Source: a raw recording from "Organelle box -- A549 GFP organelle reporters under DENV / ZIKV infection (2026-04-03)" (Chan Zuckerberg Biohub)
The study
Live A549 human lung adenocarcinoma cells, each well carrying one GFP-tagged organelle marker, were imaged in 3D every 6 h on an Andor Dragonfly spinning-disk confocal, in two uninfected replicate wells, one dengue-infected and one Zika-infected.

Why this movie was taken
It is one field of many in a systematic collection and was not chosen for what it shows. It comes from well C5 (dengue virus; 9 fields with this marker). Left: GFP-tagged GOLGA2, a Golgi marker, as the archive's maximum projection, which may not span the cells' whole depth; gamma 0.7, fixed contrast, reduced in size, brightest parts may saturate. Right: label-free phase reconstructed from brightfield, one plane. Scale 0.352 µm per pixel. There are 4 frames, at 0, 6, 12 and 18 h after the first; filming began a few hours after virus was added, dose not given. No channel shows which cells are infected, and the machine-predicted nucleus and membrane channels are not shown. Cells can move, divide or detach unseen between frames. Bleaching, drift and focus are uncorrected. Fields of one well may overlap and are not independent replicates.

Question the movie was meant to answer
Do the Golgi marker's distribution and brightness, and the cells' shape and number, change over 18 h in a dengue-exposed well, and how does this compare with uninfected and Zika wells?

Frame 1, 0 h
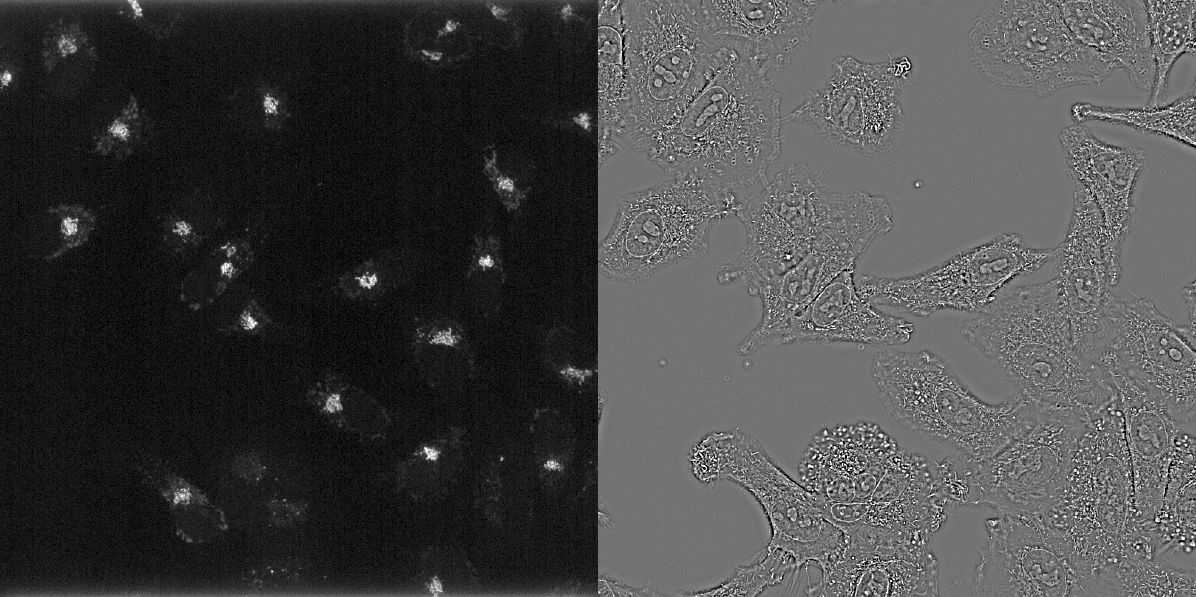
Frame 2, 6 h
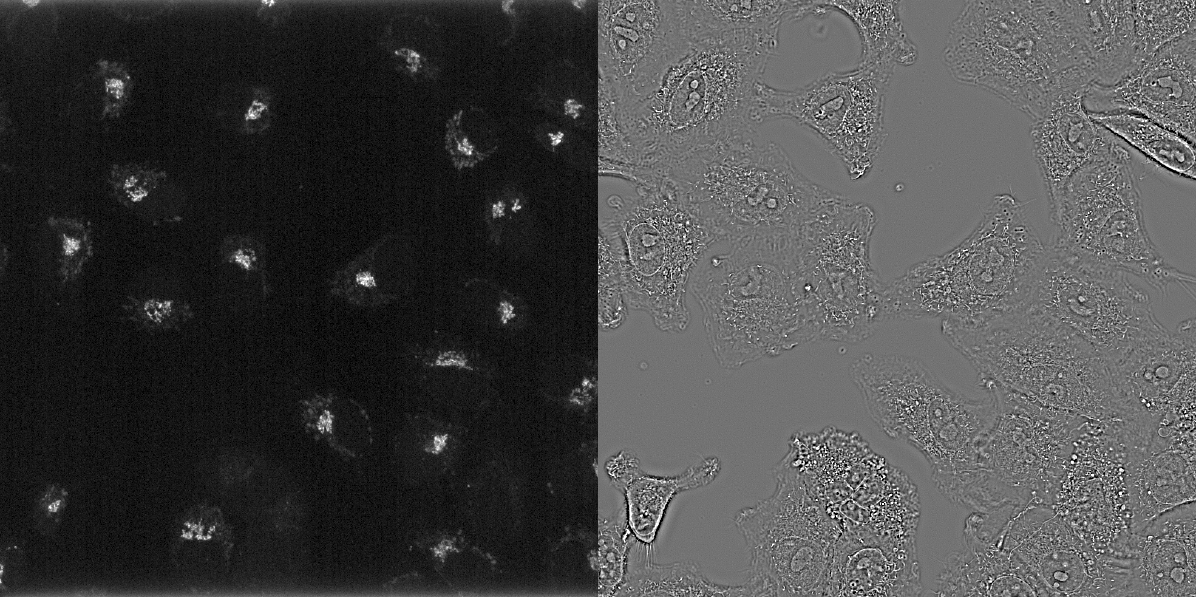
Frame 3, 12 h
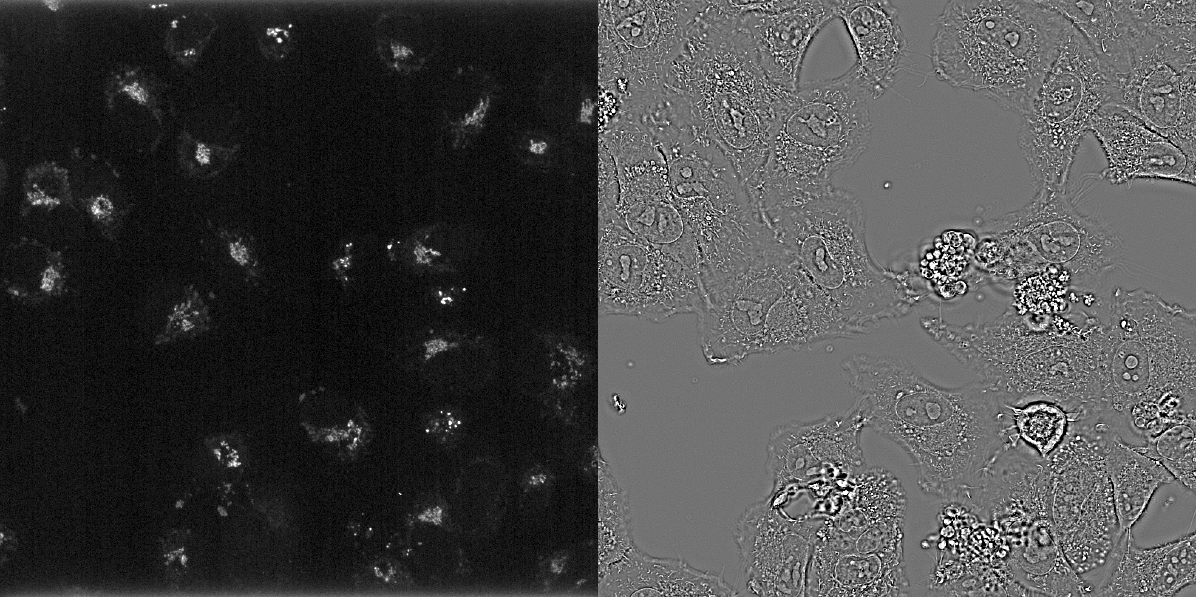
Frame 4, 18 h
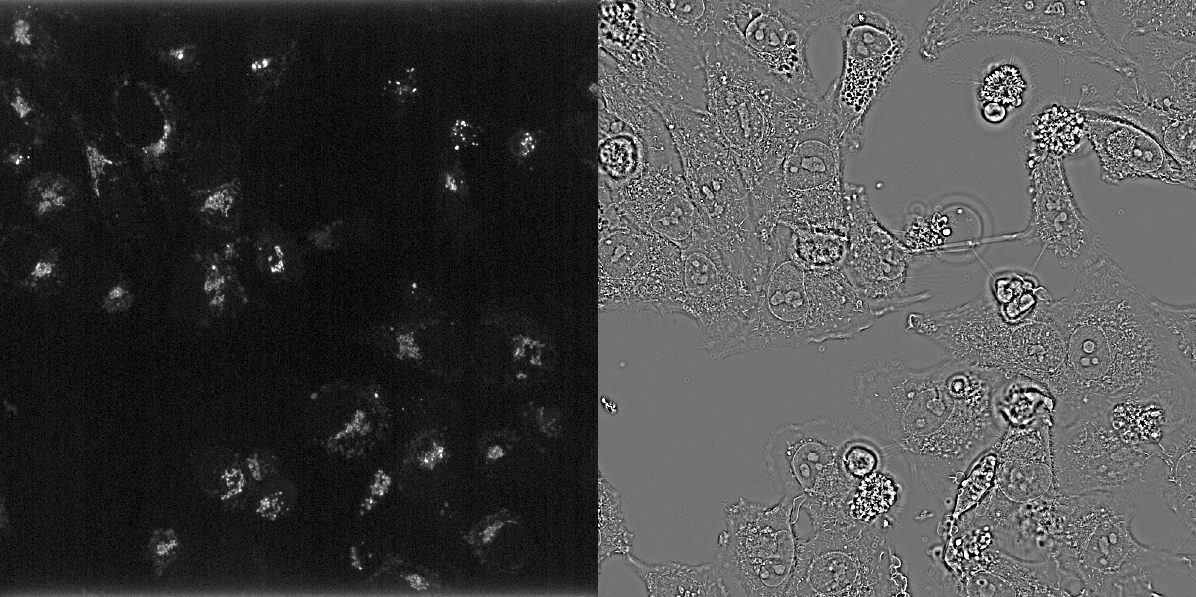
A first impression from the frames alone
Golgi condensation into bright blobs may precede vacuolation in neighbouring attached cells. At 18 h two attached cells along the top are packed with sharp-edged vacuoles. At 12 h two cells without obvious vacuoles sit at nearly the same two positions. One of these already has GOLGA2 in a few very bright, smooth, separate blobs instead of the usual reticular knot, and the matching vacuolated cell at 18 h again has saturated, smooth blobs. If these are the same cells, cis-Golgi condensation comes before visible vacuolation, so the earlier reading that the Golgi is spared at first may be wrong. The two cells are neighbours, so they could be sisters or share a local exposure. Identity across the 6 h gap is inferred from position only, and clipping may exaggerate how smooth the blobs look.

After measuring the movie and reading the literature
Golgi clumping accompanies vacuoles, seldom seen beforehand
In a dengue-exposed well, one of eight traced cells had its Golgi clearly clumped into bright blobs before it filled with vacuoles, while the other seven had ordinary-looking or only somewhat bright Golgi beforehand, so the clumping seems to go along with vacuole formation rather than reliably come first.

The Golgi of A549 cells is normally a reticular knot beside the nucleus. In this dengue-exposed well some attached cells are packed with vacuoles by 18 h. Does the Golgi clump first?

What counts against that order comes first. Of eight vacuolating cells traced back to 12 h in three dengue fields, only one had clearly blob-like Golgi while attached and without obvious vacuoles. Its neighbour, the other half of the reported pair, was unremarkable (rank 12 of 29). At 12 h the eight did not score clearly higher than 26 attached cells that never vacuolated (median 0.247 vs 0.209, p = 0.24; p = 0.66 without the prompting pair). A high score (0.30 or more) was found in 2 of the 8 and in 3 of the 26.

The observation itself holds. Two cells flank the same gap at 12 and 18 h, probably the same cells, though cells here can move nearly their own spacing in 6 h. The right cell at 12 h is the most blob-like of 29 Golgi objects (0.495, field median 0.226), and its blobs survive capping of bright pixels.

At 18 h the picture differs. Vacuolated cells score higher than the controls (0.355 vs 0.205, p = 0.0001), and the score rose in 7 of 8 against 12 of 26 (p = 0.0014; without the pair 6 of 6, p = 0.0001). So brightening into spots goes with vacuolation. Two limits apply. The rise weakens when bright pixels are capped (p = 0.058, then 0.46), so shape change is not shown; and a maximum projection of a taller cell could brighten or merge Golgi pieces. Tracing was by hand, unblinded, and from one well.

I saw vacuolated attached cells in both other dengue fields, and none in one Zika and two uninfected fields. Blob-like Golgi is not dengue-specific: rounded or dying cells in the Zika field score as high.

The best reading is that Golgi clumping and vacuolation occur within the same 6-h interval, with the right-hand cell an early example. A Golgi-first minority, or a step shorter than 6 h, remains possible. Infection, vacuole origin and mechanism are untested.

No paper accompanies the record. The nearest result opened reports expanded or dispersed GM130 Golgi in fixed dengue- and Zika-infected cells at 48 h; Zika vacuolation is known, as are vacuoles after Golgi stress. What is left as new is only the same-cell timing, in eight cells. A decisive test needs unsaturated 3D filming every 5-10 minutes with an ER lumen marker, then viral antigen staining.

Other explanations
1. Golgi clumping is a real early step in a subset of cells: about 20%. For: 1 clear case of 8, top of 29. Against: the other 7 precursors lie at the 30th-93rd percentile and 3 of 26 non-vacuolating cells scored 0.30 or more.
2. General dying or rounding: most high 12-h blob scores in dengue, and most of the top eight in Zika, are in or beside rounded, blebbing or dead cells. The target was flat and attached, but may have been an early dying cell; about 30% as a contributor.
3. Recent division with Golgi reassembling: about 10%. Retraction-like fibres on the right cell; but interphase nucleus and an unaffected left cell.
4. Wrong identity over 6 h: about 15%.
5. Projection or thickness: vacuolated cells look taller, which could stack or brighten Golgi signal at 18 h; untested, and consistent with loss of the group effect after capping. About 25% as a contributor to the 18-h rise.
6. Clipping alone as the source of the right cell's blobs at 12 h: under 5%.
These overlap.

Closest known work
Nearest: PMC8648732 (opened, passages): dengue and Zika expand or disperse GM130 (GOLGA2) Golgi as a Golgi stress response. Same protein and viruses; differs in fixed BHK-21, Vero E6 and mosquito cells at 48 h, dispersal rather than clumping, and no vacuoles or timing in the passages read.
PMC6971992 and PMC7508361 (opened): Zika causes cytoplasmic vacuolation and paraptosis-like death; the former attributes ER-derived vacuoles to Monel et al. 2017 (not opened). Different virus, no Golgi sequence in passages read.
PMC3726774 (opened): Golgi stress plus HSP47 knockdown gives Golgi disassembly and vacuoles near it; NIH3T3, no virus.
PMC11627363 (opened): avian influenza swells and fragments Golgi in A549; different virus.
PMC8121593 (opened): dengue coculture vacuolates blood monocytes; different cells.
Left as new: same-cell timing of GOLGA2 clumping and vacuolation in dengue-exposed live A549 cells, at 6-h resolution, 8 cells, one well.

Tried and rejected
A first segmentation script returned no output, replaced by a check. Whole-frame cross-correlation gave no usable drift: 0 px for GFP (likely locked on fixed pattern), incoherent for phase; drift not corrected. Two folder labels were swapped in a check ('ZIKV5?' is U2_3, 'U2_3?' is ZIKV5), corrected from a check on. Field-median blobness does not separate dengue from control (18 h: DENV 0.284, 0.244, 0.169; uninfected 0.213, 0.205; Zika 0.162), so no well-level claim. The Zika field has several scores of 0.43-0.51, as high as the target, mostly in or beside rounded or dead cells. A paired test without controls (p = 0.023) was superseded by a check. Shape after capping did not show a group effect (p = 0.058 at 200, 0.46 at 170). DENV0 (113,341), cited earlier as a non-vacuolating high scorer, was dropped because its 18-h Golgi object merges with a corpse.

